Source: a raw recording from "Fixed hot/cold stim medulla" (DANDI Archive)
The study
Live larval zebrafish are imaged by two-photon microscopy while the water flowing past them is warmed and cooled, to ask how neurons of the medulla (hindbrain) represent hot and cold.

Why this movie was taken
It is one of many planes recorded one after another, each during its own run of the same sequence. It was not chosen for what it shows and may be uneventful. Fish 88, 6 days old, nac -/-, Elavl3-H2B:GCaMP6s; plane index 14, aimed at the medulla, possibly including neighbouring regions. Each small spot is a neuronal nucleus, brighter when its neuron is active. One grey panel, 171 frames, 0-1068 s; each averages 15 raw frames (6.3 s), hiding faster changes. Pixels 0.893 µm; fixed contrast, gamma 0.75, light smoothing. Motion and bleaching are uncorrected; focus may drift, and the view may be rotated or mirrored. Approximate water temperature (°C): 24.8 at 0 s, 18.6 at 77, 25.2 at 102, 24.1 at 135, 30.9 at 160, 28.7 at 194, 33.8 by 221, 31.8 at 318, 18.4 at 413, held to 497, 25.1 at 541, held to 626, 32.7 at 668, near 32.2 to 741, 25.4 at 808, 24.2 at 868, 18.4 at 920, held to 971, 29.1 at 1005, 25.3 at 1051, 30.5 at 1068.

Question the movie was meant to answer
Does fluorescence of nuclei in this plane change with water temperature, and if so where and when?

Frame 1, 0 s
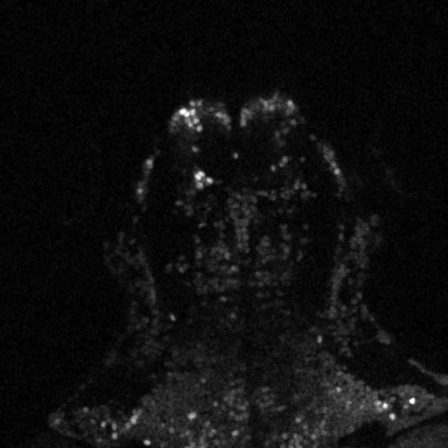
The neurons here belong to the hindbrain of a six-day-old zebrafish, and each carries GCaMP6s in its nucleus. When a neuron fires, calcium enters it and spreads to the nucleus, so the reporter brightens and then fades over seconds. In other work on larval zebrafish, heat signals from sensory neurons of the head, especially the trigeminal ganglion, reach hindbrain circuits, some carrying temperature level and others its change, and these shape swimming. The experiment asks whether nuclei in this plane follow warming, cooling or a held temperature.

At 0 s the water is about 24.8 °C, before the first cooling. Most neurons are dim, including the medial columns, which flank dark zones that are probably neuropil, and the densely packed broad end, probably the rostral side. A few stand out: a tight group in one of the paired lobes at the narrow end, a smaller cluster nearby on the same side, strips along both lateral margins, and scattered nuclei at the broad end. The bright groups are stronger on one side, which could reflect one-sided activity, a tilted plane or uneven expression. One frame cannot separate ongoing firing from high resting reporter level, so these cells are a baseline and not yet a temperature response.

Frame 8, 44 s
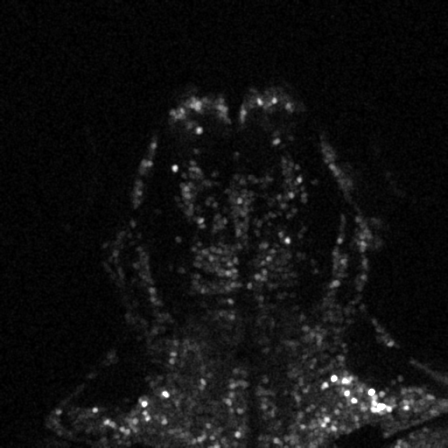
As the water cools from about 24.8 °C toward 18.6 °C, neurons near the lateral edge of the broad end probably become active. The brightest group lies on one side: a few far-lateral nuclei brighten by 13 s, others farther medial join at 25-31 s, and a dense cluster is very bright by 44 s. Nuclei on the opposite side look dimmer and sparser, but that side is dimmer from the start; relative to resting signal, both sides rise by about 70% by 44 s. This stepwise recruitment suggests neurons driven by falling or low temperature at different thresholds, although the slow nuclear reporter also delays the signal, and spontaneous activity or swimming could produce a similar rise on this first pass.

The bright group in the narrow-end lobe and the cluster nearby fade by 25 s. Neighbouring nuclei change in the same period, so the focus probably shifted, and that fading cannot be read as suppression by cold. From 25 s the cell pattern is steadier while the lateral nuclei keep brightening, as do a few isolated neurons beside the medial columns, which favours real calcium rises there.

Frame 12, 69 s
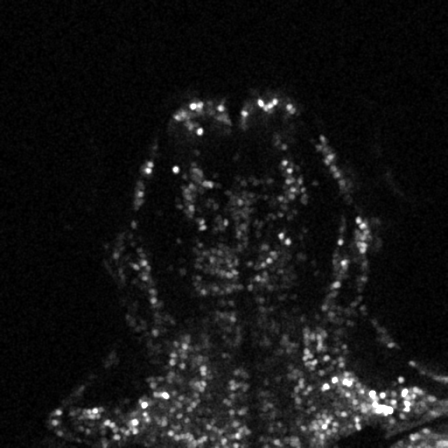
Recruitment now spreads well beyond the first lateral cluster as the water nears its cold minimum, consistent with more neurons joining at low temperature or after longer cooling. From 57 s, nuclei brighten in the lateral columns where the broad end narrows, more strongly on the side of the bright cluster, and in the far-lateral tissue. By 63 s, neurons in both narrow-end lobes follow, then a group along one lateral margin by 69 s. The first cluster stays very bright, at or near display saturation, so any adaptation there would be hidden.

Several lobe and margin nuclei brighten in place while the medial columns as a whole rise much less, with only a few of their nuclei becoming bright, which argues against a uniform effect of cold on GCaMP6s fluorescence. However, haze at the broad end also resolves into distinct nuclei on both sides at once, so a focus shift probably contributes there. The lobes' return to brightness further weakens cold suppression as an explanation for their earlier fading. Rewarming will test whether these cells follow cold itself.

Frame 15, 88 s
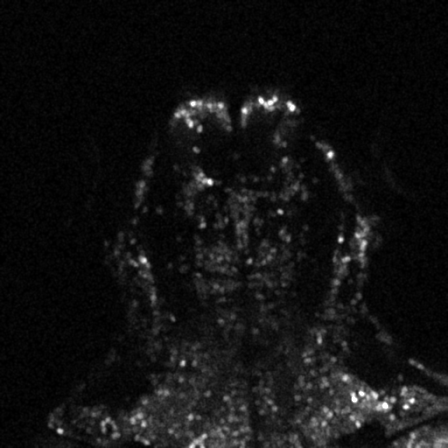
As the water passes its minimum near 77 s and rewarms to roughly 21-22 °C, the cold-associated lateral neurons are probably losing their drive, although tissue movement adds to the change. The dense cluster at the broad end is at its brightest at 75 s, thins at 82 s, and by 88 s keeps about a third of its rise. The lateral columns where the broad end narrows fade faster, while neurons in the adjoining lateral margins peak at 82 s and still keep more than half of their rise at 88 s. Calcium clearing from nuclei after firing stops could take this long, and the staggered timing argues against a single optical cause.

However, medial nuclei fade too, an isolated bright neuron near one lobe disappears at 82-88 s, and ring-like groups appear at the opposite broad end, so different cells are entering the plane. Probably the change of temperature itself moves the tissue or focus, which also makes the columns' earlier recruitment less secure.

Neurons in both narrow-end lobes remain bright and some strengthen, and the small medial cluster of the first frame is bright again by 82 s, so fluorescence has not fallen uniformly. Whether they respond to cold, its reversal or neither remains open; a second cooling is the better test.

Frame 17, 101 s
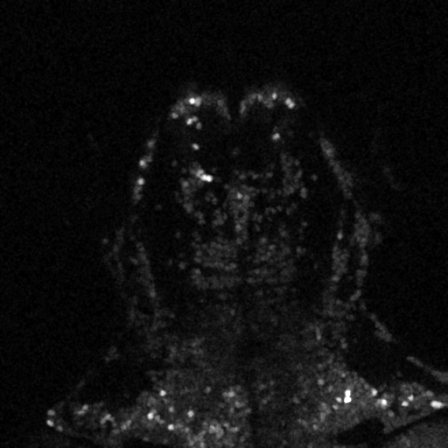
The neurons that were bright in the cold keep losing signal as the water returns to about 25 °C, consistent with their drive ending and calcium clearing over seconds. The lateral columns are already near their resting level at 94 s and faint by 101 s, and the lateral margins follow. Nuclei in both narrow-end lobes, which had outlasted the first rewarming, now fade too, especially on the side opposite the small medial cluster.

A few neurons brighten instead: by 101 s two nuclei in the lateral margin near that cluster and scattered nuclei at the broad end. Rising or restored temperature may excite them. The small cluster is also still bright, but it had returned by 82 s, when the water was only about 20 °C, so return to the starting temperature cannot explain it. The ring-like groups lose their shape, the isolated medial neuron is fading out, and tissue gaps at the broad end change outline, so the plane is still shifting. The medial columns look alike at the start and near 88 s, two times when the cluster was bright, so the position of the plane may decide when it is seen. Warming above 25 °C should help separate these.

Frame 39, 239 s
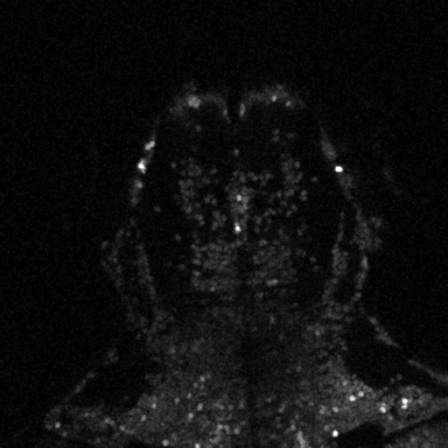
Fast warming probably recruits one side of the medulla in brief bursts, on top of a few steadier warm-active neurons. As the water heats from 25 to 31 °C, nuclei brighten at 157-163 s in the transverse medullary rows on the small cluster's side, together with many at the broad end, while the opposite rows change much less; the burst is over by 169 s. Rows on the same side brighten again at 214-226 s, as the water reaches about 34 °C. In other work, many larval hindbrain neurons are tuned to turns toward their own side (PMC4841782), so heat-evoked turning is a possible cause, but no movement was recorded.

Several nuclei in the lateral margin beside the small cluster are the best candidates for a longer warm signal: one is bright at 126-144 s, near 24-26 °C, and two or three are strong from 170 to 239 s. One midline nucleus and one in the opposite margin brighten by 239 s. Before the heating, at 113-138 s and about 24-25 °C, two matching groups in the rows beside the midline were active on both sides.

The plane still shifts: column shapes differ at 126-144 s, then resemble the 101 s pattern again at 170 and 214 s. The rows keep their layout as the first burst starts, so refocusing alone is unlikely to explain it. The small cluster and the lobe nuclei stay dim after the earlier pattern returns, so their brightness at 101 s probably included real activity. The cold-associated lateral columns also remain quiet, consistent with a preference for cold, though the shifts limit that conclusion.

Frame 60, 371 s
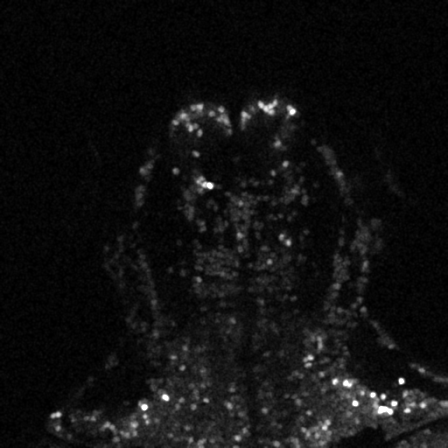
Falling temperature now probably drives neurons at the broad end, rather than absolute cold. While the water stayed hot, from 239 to 327 s, the population was mostly quiet: the single nucleus in the opposite margin and several broad-end neurons dimmed by 264 s, while a few midline and margin nuclei stayed moderately bright. By 352 s, at roughly 27 °C, lateral nuclei have brightened on both sides of the broad end; the cluster's side is brighter, but it was also brighter at rest. That water is still warmer than at the start, so these cells may signal cooling or relief from heat. The first nuclei in the lateral column on the cluster's side join by 364 s, near 25 °C.

By 371 s, near 24 °C, both lobes are bright, as are the small medial cluster, which has been rising since about 345 s, and a pair in the opposite column. The margin warm candidates have faded. However, the lobes and medial columns change shape after 352 s, so a shifting plane could contribute. The broad-end onset is firmer because the medial columns had changed only moderately from the hot period by 352 s.

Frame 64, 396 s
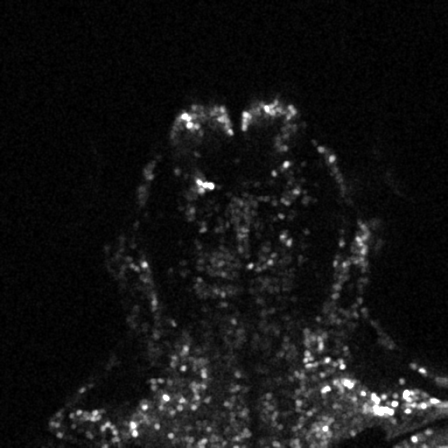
As cooling continues from about 24 to 21 °C, more neurons join those already active at the broad end, so the cold-linked response largely repeats. In the lateral columns where the broad end narrows, the first nuclei seen on the cluster's side are joined by many more on both sides from 377-383 s, and a row on the cluster's side keeps growing through 396 s. Neurons in the adjoining lateral margin follow, mostly at 390-396 s. The gradual rise fits staggered recruitment plus slow nuclear calcium build-up.

The columns responded near 21 °C on the first, slightly slower cooling but at about 25 °C on the cluster's side and 23-24 °C on the other side now, so cooling rate or preceding heat probably matters, not a fixed cold threshold. One far-lateral nucleus fades while its neighbours brighten, and the opposite-column pair holds position and brightness, so a uniform optical effect is unlikely, though small focus changes remain possible.

The small medial cluster keeps brightening to 396 s, below 22 °C, so its signal does not simply follow the starting temperature. The tissue is still moving through the plane, so neither cooling nor focus can yet be named as the cause.

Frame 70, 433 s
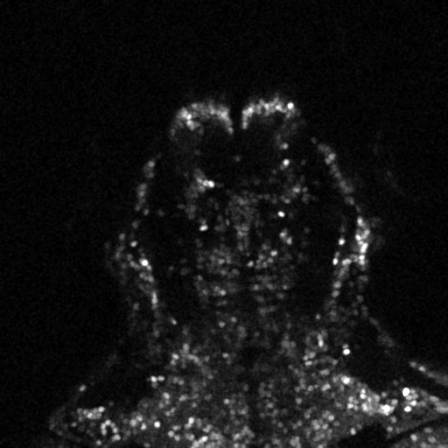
The water reaches about 18.4 °C near 413 s and is then held, yet many broad-end neurons lose activity, which suggests they mainly signal falling temperature or adapt to steady cold. The dense lateral cluster stays strongest to about 408 s, then thins from 415 s, leaving a few bright nuclei by 433 s. The lateral columns where the broad end narrows dim over the same frames. Fading over tens of seconds fits declining firing plus slow nuclear calcium clearance.

Neurons in the adjoining lateral margin instead strengthen to about 415-421 s and largely stay bright, so they may carry a more sustained cold signal. One nucleus on either side of the midline brightens and persists, while a lateral nucleus beside the columns rises only at 427-433 s. These opposing changes argue against bleaching, although sharper transverse rows hint at a small focus shift.

The end of cooling is therefore enough to quiet these neurons. The fading at 82-88 s was faster, though: the cluster lost half its rise in about 13 s then, against about 25 s now, so rewarming probably hastened that loss by removing the remaining cold drive, with tissue movement adding to it.

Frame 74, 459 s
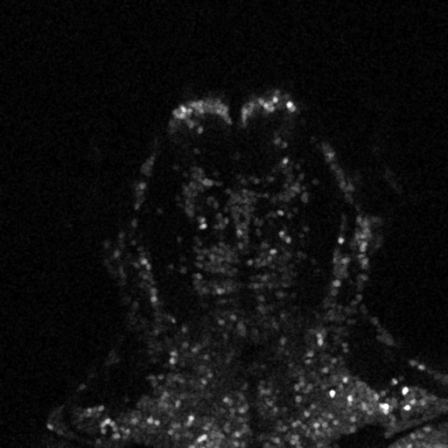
With the water held near 18.4 °C, most neurons recruited by cooling continue to quiet down, which favours adaptation or a response to falling temperature over a signal for cold itself. The dense broad-end cluster thins further, and the lateral columns become sparse on both sides. The lateral-margin group, still bright at 440 s, fades steadily from 446 to 459 s, so it outlasted the cluster but was not truly sustained as I suggested earlier. The late-rising nucleus beside the columns also fades by 446-452 s, so its activity was brief.

A few neurons hold their signal: several far-lateral nuclei at the broad end, one inner-margin nucleus and one in a lobe. These are the best candidates for coding steady cold, though high resting reporter level could look the same. One broad-end nucleus brightens alone by 459 s, probably spontaneously.

The small medial cluster dims by 452 s, but nearby columns change shape, so a shifting plane may contribute there.

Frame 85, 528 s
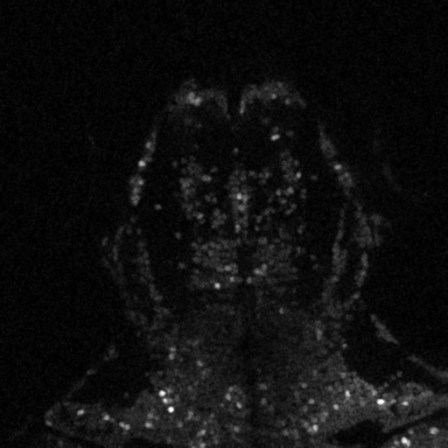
Rewarming now appears to switch off the few neurons still active in steady cold and to recruit a different set. While the water stayed near 18.4 °C, the inner-margin nucleus, a close pair beside the medial column on the small cluster's side and a few lateral broad-end nuclei remained bright to about 503 s, while the pair in the opposite column was already declining. By 515 s, near 21 °C, the inner-margin nucleus and the close pair dim and one of the bright broad-end nuclei fades, as expected if sustained cold drive is ending.

At 515-528 s, near 21-23 °C, midline nuclei and nuclei in both lateral margins begin to brighten, more clearly in the margin beside the small medial cluster. A single nucleus near the lobe on the dense cluster's side is also bright by 528 s. The small medial cluster itself stays dim throughout, so rising temperature alone does not activate it.

Columns and lobes largely keep their shape until 515 s, making the early exchange more convincing. By 528 s they change and the broad end turns hazy, so the lobes' dimming, the midline nuclei and three newly bright broad-end nuclei may partly reflect a shifted plane.

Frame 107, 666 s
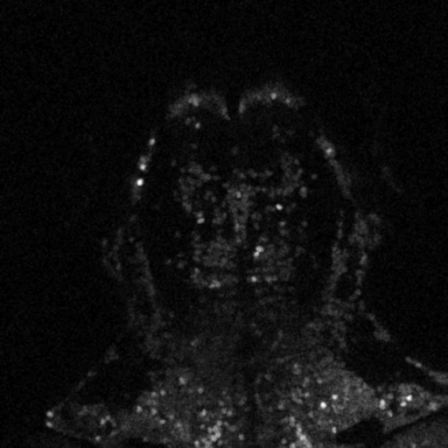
Two matching groups of neurons beside the midline, in the transverse medullary rows, probably become active as the water returns from cold to 25 °C. They are faint at 528 s, appear on both sides by 534 s, are bright at 540 s while warming ends, and stay strong at about 558-590 s with the water held near 25 °C. They weaken from about 600 s and are mostly dim by 635 s. Similar groups were active at 113-138 s, after the first rewarming. The plane sat in a similar position then and moves away as they fade, so focus may shape both onset and end, but a response to rewarming or linked swimming activity could explain the repeat.

New heating toward 32 °C brings another one-sided burst, now on the dense cluster's side. From 641-647 s, near 29-30 °C, several nuclei brighten in the transverse rows on that side and many at the broad end, with the lateral margin on that side by 653 s, while the opposite rows stay dim. A few row nuclei remain bright at 666 s. The bursts during the first heating were on the other side, so a fixed tilt of the plane cannot explain the one-sidedness; alternating turning activity is a possible cause that was not recorded.

The small medial cluster stays faint through the hold, apart from a brief weak rise at 653 s. In the margin beside it, two nuclei already active at 25 °C stay bright and a third joins by 666 s. The columns change shape by then, so that late recruitment is uncertain.

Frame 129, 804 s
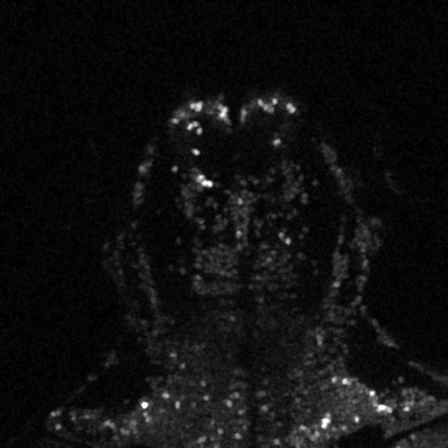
Cooling from 32 °C again activates the broad-end neurons before the water is cool in absolute terms, supporting a response to falling temperature. A few lateral nuclei brighten by 760 s, near 30 °C. Others join by 779 s on both sides, with a rise relative to rest that is at least as large on the side opposite the dense cluster, while the medial columns keep their shape.

During the hot hold, margin neurons probably carry a warm signal: several stay bright to about 729-735 s beside the small cluster, and one in the opposite margin peaks near 710 s. Both sides fade by 748-779 s as heat falls, although the neurons beside the small cluster were already active at 25 °C. A few midline nuclei strengthen at 710-760 s and then weaken.

A single nucleus near the lobe on the dense cluster's side brightens by 760-779 s. It also brightened near 352 s, at the same stage of the earlier cooling from heat, so it may respond to falling temperature. The small medial cluster itself stays dim until about 785 s. By 804 s, near 26 °C, both lobes and this cluster become very bright, much as at 371 s. The columns change shape then too, so the plane may be repeating its movement with temperature.

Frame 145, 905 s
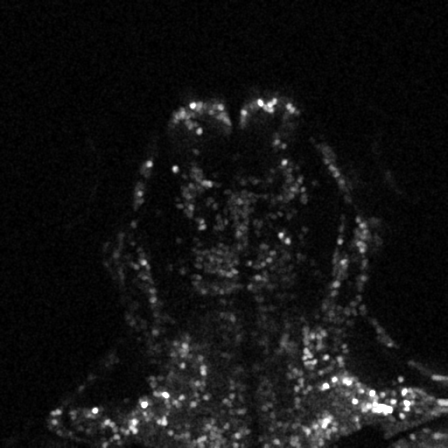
The broad-end neurons quiet during the near-steady interval and return when cooling resumes, strong evidence that many signal falling temperature. Between about 25 and 24 °C, most of those active at 804 s fade by 854 s, though a few far-lateral nuclei stay bright and two others flash briefly near 836 s. At 873 s, just after the new cooling begins, nuclei in the same places brighten again, and more join by 886 s.

The lateral columns, nearly quiet through the fall from 32 to 25 °C, start near 22 °C and are strong by 905 s, near 20 °C, with both lateral margins. Since the two ramps had similar rates, these cells probably need cooling combined with low temperature; the earlier onset near 24-25 °C during the faster cooling at 364-377 s suggests that limit shifts with rate or history.

The very bright small medial cluster fades to about half by 854 s and dims further to 898 s while the water is cooling again, so it is driven neither by cold nor by falling temperature alone, and movement of the plane probably contributes. Haze at the broad end also resolves into nuclei by 905 s, so a focus shift may inflate the late recruitment.

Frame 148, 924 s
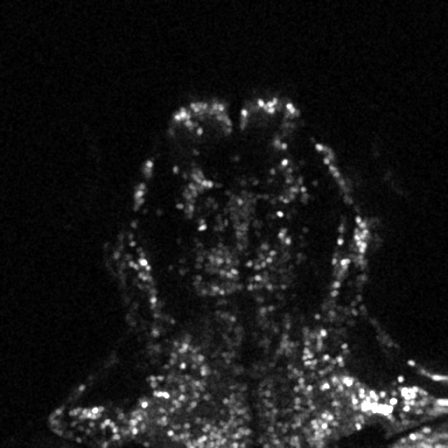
The last stage of cooling, from about 20 °C to 18.4 °C, keeps driving the broad-end and margin neurons, while the lateral column on the cluster's side stops gaining and may already be weakening. The dense cluster becomes fuller through 924 s, far-lateral nuclei on the opposite side strengthen, and neurons in both lateral margins brighten in place, mostly at 911-917 s. As on the second cooling, the margin response builds late, consistent with a drive that needs deeper or longer cooling plus slow nuclear calcium build-up.

On the cluster's side, the column's bright row peaks near 911 s and then softens, although one nucleus above it brightens by 917 s; the opposite column is still gaining. One paramedian nucleus switches on at 917-924 s, while the isolated neuron near one lobe fades.

This same isolated neuron, seen in the same place, vanished near the first cold minimum as well. It disappears each time the medial columns take on their cold outline, so tissue movement is more likely than cold suppression. Many broad-end nuclei sharpen together by 924 s, so a focus shift probably adds to the apparent recruitment there and in the lobes.

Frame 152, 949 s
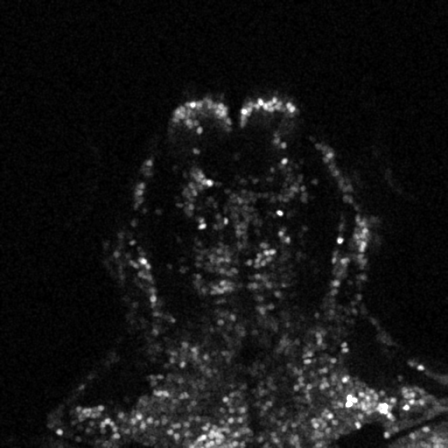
Most cooling-driven neurons are quieting again while the water is held near 18.4 °C, which repeats the second cold hold and strengthens the case that they signal falling temperature or adapt within tens of seconds. The dense broad-end cluster is still near saturation at 930 s, thins from 936 s, and keeps only a few very bright nuclei by 949 s. The lateral columns fade alongside it, and far-lateral neurons on the opposite side weaken too. In the margin on the cluster's side, neurons fade slightly later than the cluster, keeping most of their brightness to about 942 s, a smaller lag than in the second hold.

The inner-margin nucleus and a close pair beside the medial column on the small cluster's side remain bright, as they did through most of the second hold, so they are candidates for steady cold. A single nucleus on the other side of the midline is also bright, but it faded within a minute of the start of the second hold, so it is probably not a steady signal. Two adjacent nuclei at the column's outer edge become bright by 936-942 s, so the loss is not uniform. Both lobes fill in from 930 s, but the broad end turns hazier by 949 s, so a focus shift probably contributes to both changes.

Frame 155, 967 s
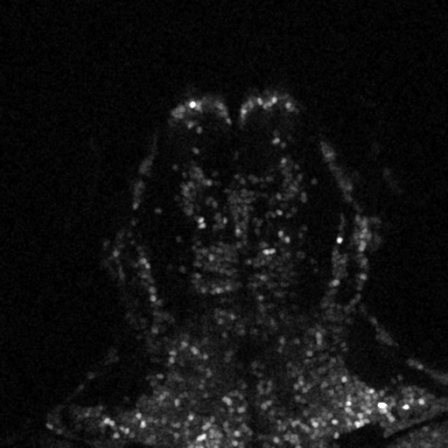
Adaptation to steady cold goes further, leaving only a few neurons active near the end of the 18.4 °C hold. The dense broad-end cluster thins progressively until one far-lateral group dominates, and the two nuclei at the column's outer edge fade by 961 s, so their activity was brief. Both lobes and the outer margins also dim from 955 s.

The inner-margin nucleus, one lobe nucleus and two adjacent nuclei beside the midline stay bright, as does a pair in the transverse rows whose neighbours fade. Repeated persistence in the second hold makes the inner-margin nucleus the strongest candidate for a steady-cold signal. A high resting reporter level is unlikely there, because this nucleus is dim whenever the water is warm, although movement of the plane could still help to hide it. A bright paramedian nucleus on the same side as the inner-margin nucleus fades by 961 s, as it did early in the second hold.

The selective losses favour falling calcium, but the rows become more even and the margins smoother, so a small focus shift probably adds to the widespread dimming.

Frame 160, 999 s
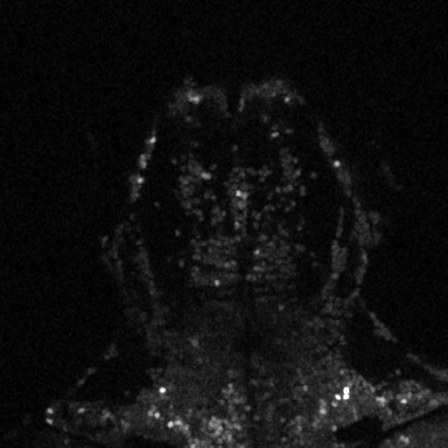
Rapid rewarming again exchanges one set of active neurons for another, much as at 515-528 s, which strengthens the case that both sets follow temperature. The inner-margin nucleus is still bright at 980 s, near 21 °C, weakens by 986 s and is lost by 993 s. The pair in the transverse rows and the two adjacent nuclei beside the midline fade over 980-986 s. Loss of steady-cold drive, followed by slow nuclear calcium clearance, would explain this timing.

From 986 s, near 23 °C, one lateral margin brightens, with several nuclei strong by 999 s, near 27 °C. A midline nucleus follows by 993 s and a nucleus in the opposite margin by 999 s. Starting below 25 °C, they probably signal rising temperature as well as heat.

At the broad end, a close pair brightens at 980 s, dips and returns, so its link to warming is unclear. The tissue shifts and the broad end turns hazy, so part of the wider dimming there is probably focus.

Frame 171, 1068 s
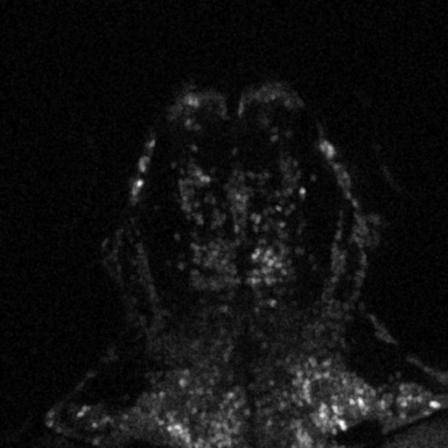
A one-sided population of neurons probably becomes active during the last fast warming, from about 25 to 30.5 °C. By 1068 s, many nuclei brighten in the transverse rows and at the broad end on the dense cluster's side, while the opposite rows barely brighten. Nuclei in both lateral margins also strengthen, as expected for warm candidates. One-sided bursts accompanied earlier fast warming too: on the opposite side at 157-163 and 214-226 s, and on this side at 641-672 s. A link to heating is therefore more likely than a chance event, and because the side changes, neither a fixed tilt of the plane nor a fixed bias of the circuit explains it. In other work, hindbrain neurons are tuned to turns toward their own side (PMC4841782), so heat-evoked turning is a reasonable guess, though no movement was recorded. The columns change shape, so a plane shift may add to the signal, and a single final frame cannot show how long it lasts.

Before this, cooling from 29 to 25 °C recruited only scattered broad-end nuclei, and the close pair was gone by 1011 s. A similar fall from 32 °C had also recruited few nuclei, somewhat more strongly on the lateral flank opposite the dense cluster, and the plane differed between the two, so no dependence on starting temperature can be claimed from them.

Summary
Neurons in this plane report temperature mainly as change, and cooling recruits far more of them than heat. During the first cooling (0-77 s), a dense lateral cluster at the broad, rostral end became active, followed by the lateral columns and then the margins. Cooling from about 32 °C reactivated broad-end neurons by 345-352 s, while the water was still warm, then the columns from 364-377 s and margin neurons by 396 s. Most quieted within tens of seconds of the 18.4 °C hold, margin neurons last, which fits adaptation plus slow nuclear calcium clearance; rewarming straight after the first cooling silenced them about twice as fast. The pattern largely repeated at 760-967 s: broad-end neurons fired from 760 s, paused near 25-24 °C, and resumed with columns and margins as cooling continued. A few neurons stayed bright in steady cold and dimmed on rewarming (515 and 986-993 s). Heating engaged scattered margin and midline neurons, and brief one-sided bursts in the transverse rows and broad end (157-163, 214-226, 641-672 and 1068 s). The likely input is trigeminal and other head thermosensory neurons, known from other work but not seen here.

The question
The movie answers it partly. Yes for cooling: broad-end neurons brightened on repeated coolings (13-75, 345-408, 760-804, 873-930 s) and faded in the holds (415-459, 936-967 s), supporting a falling-temperature signal. Three other planes of this fish, including a much more dorsal one, show the same cooling responses, so they are not an accident of this plane. Lateral columns joined at about 21-25 °C, depending on the cooling. One inner-margin nucleus is the best steady-cold candidate (414-508, 917-980 s); it was dim whenever the water was warm. Warm responses are weaker: margin nuclei at 170-239, 641-735 and 986-999 s, some already active at 25 °C, plus the one-sided bursts. A dorsal plane of another fish responded strongly to heat, so weak heat signals here need not hold for the whole medulla. The plane shifts reproducibly with temperature change, as lobe and column outlines at 239 and 1068 s versus 459 and 924 s show. Signals from the lobes, the small medial cluster and one isolated neuron rise and fall partly with this movement and remain unresolved, as do exact cell counts. The cooling response looks stronger on one side of the broad end, but that side is also about twice as bright at rest, and the relative rises are similar. Motion-corrected traces and repeated trials are needed.

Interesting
1. Fast heating set off brief one-sided bursts in the transverse rows, on the small cluster's side at 157-163 and 214-226 s and on the other side at 641-672 and 1068 s. Neighbouring planes of this fish burst on the same heating ramps, sometimes on the other side. Because the side switches, fixed tilt or fixed lateralisation is unlikely. In other work, hindbrain neurons are tuned to turns toward their own side (PMC4841782), so the bursts may accompany heat-evoked turns. Confidence that they are real activity: moderate to high; that they reflect turning: low, since movement was not recorded. Record tail movements or motor-nerve activity during imaging and test whether burst side predicts turn side.

2. The lateral columns stayed nearly quiet from 32 to 25 °C at 741-808 s yet responded when cooling continued below about 22 °C at a similar rate. They may combine cooling with low temperature, while broad-end neurons signal cooling over a wider range. The limit is not fixed: the somewhat faster cooling from 32 °C recruited them near 24-25 °C. Confidence: moderate. Apply equal small cooling steps from different starting temperatures and at different rates, in random order.

3. Neurons in the transverse rows formed matching groups on both sides after each return from cold to 25 °C (113-138 and 534-622 s), and two neighbouring planes also showed row activity then. They might signal relief from cold or accompany forward swimming. Confidence: low to moderate, because the plane sits in a similar position both times. Repeat with the focus locked, a temperature-insensitive nuclear marker and recorded swimming.

